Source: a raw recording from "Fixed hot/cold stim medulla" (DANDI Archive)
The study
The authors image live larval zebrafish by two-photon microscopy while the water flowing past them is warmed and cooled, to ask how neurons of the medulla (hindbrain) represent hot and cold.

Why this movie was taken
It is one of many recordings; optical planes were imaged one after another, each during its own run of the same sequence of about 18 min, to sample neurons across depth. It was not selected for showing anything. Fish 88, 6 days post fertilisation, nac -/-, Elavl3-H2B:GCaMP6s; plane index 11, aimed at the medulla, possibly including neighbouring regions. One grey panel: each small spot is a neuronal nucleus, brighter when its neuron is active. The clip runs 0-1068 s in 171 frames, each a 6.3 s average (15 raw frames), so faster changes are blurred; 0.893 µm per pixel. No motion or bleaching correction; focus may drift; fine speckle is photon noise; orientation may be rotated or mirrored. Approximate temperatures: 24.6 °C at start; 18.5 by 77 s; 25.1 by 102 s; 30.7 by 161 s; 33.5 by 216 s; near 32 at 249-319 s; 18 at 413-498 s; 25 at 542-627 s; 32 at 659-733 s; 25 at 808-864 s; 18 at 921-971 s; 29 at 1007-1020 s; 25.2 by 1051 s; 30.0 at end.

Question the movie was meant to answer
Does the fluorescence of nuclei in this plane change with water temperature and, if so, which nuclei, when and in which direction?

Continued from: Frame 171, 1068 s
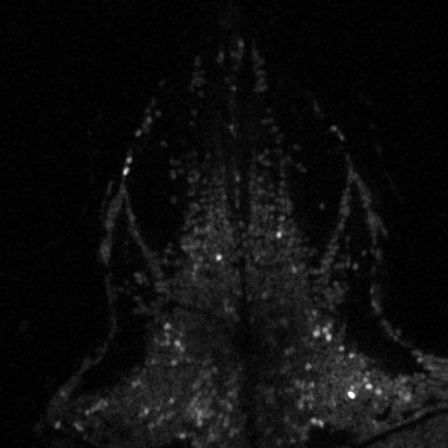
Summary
Temperature-sensitive sensory neurons, probably including trigeminal ones, appear to drive hindbrain neurons whose firing nuclear GCaMP6s reports slowly. Neurons in the lateral wings of the broad end were the main responders. They became active on both sides during the first cooling (about 25-82 s), the second (327-415 s), the step from 32 to 25 °C (754-804 s) and the third cooling (867-936 s), with a weak response near 1049 s. A small dip from 30.7 to 28.6 °C (161-194 s) did not recruit them. In all three deep coolings, recruitment spread to inner-strand and many medial-row nuclei as the water passed about 20-19 °C, then in the two cold holds much of the activity waned at constant 18 °C.

Warming quietened the wings, apart from a compact rebound or warming-onset set (107, 534, 999 s). Two narrow-end strand nuclei fired through both 32 °C holds, while a transverse medial set fired mainly near 24-26 °C. Widespread bursts at 126, 220, 540, 641-653 and 1005 s were brief. The sampled depth shifted repeatedly with recent temperature change: cooling moved it one way, warming the other, and it relaxed during holds.

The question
Largely answered for populations, partly for single cells. Yes, fluorescence changes with temperature: many lateral-wing nuclei on both sides brighten during cooling and dim during sustained cold or rewarming. The best evidence is 31-44 s and 861-880 s, when both wings rose while depth was almost constant. Two neighbouring planes of this fish and one plane of another fish show the same rises in the three deep coolings, so focus alone cannot explain them. Brightening from 754 s, within the warm range, favours falling temperature over cold itself, but it was modest in the neighbouring planes and not clear in the other fish. More nuclei were brighter than dimmer at 465-496 s than at 25 °C at similar depth, so some cold-level signal remains. The strand pair gives a firm warm response: at similar depth it was roughly three to five times brighter at 32 °C (276-314, 722-741 s) than at 25 °C (597-628 s), though warming to 25 °C also excited it briefly. Temperature-linked depth shifts prevent reliable tracking of many other nuclei, so exact tuning and cell counts remain unresolved.

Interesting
1. Wing activity wanes at constant 18 °C (415-465 s, 936-967 s). The circuit may emphasise change over level, through adaptation in sensory neurons or inhibition in the hindbrain. I am fairly sure, because the wings were dimmer at 433 s than at 75 s at similar depth and temperature, and other planes wane too. Recording sensory ganglion and hindbrain together, with several cooling rates and volumetric tracking, would locate the adaptation.

2. Inner-strand nuclei reach half their rise at 62-69, 402-408 and 910-917 s, each time near 19-20 °C, although cooling had lasted from about 40 to 90 s. A colder threshold therefore fits better than a fixed delay; the wings reach half-rise earlier, at about 21-27 °C. The order is fairly secure and recurs in neighbouring planes; relay from the wings is not excluded. Small temperature steps would test thresholds, and silencing wing neurons would test relay.

3. Many neurons fire together at 220 and 1005 s, including the same trio beside one strand, then fall quiet while the water stays warm. These may be heat-evoked motor bursts, but similar bursts at 126 and 540 s came in water near 24-25 °C, so heat is not required. I have moderate confidence in the bursts and low confidence in their cause. Tail recording with faster imaging, plus a stable structural marker, would test this.

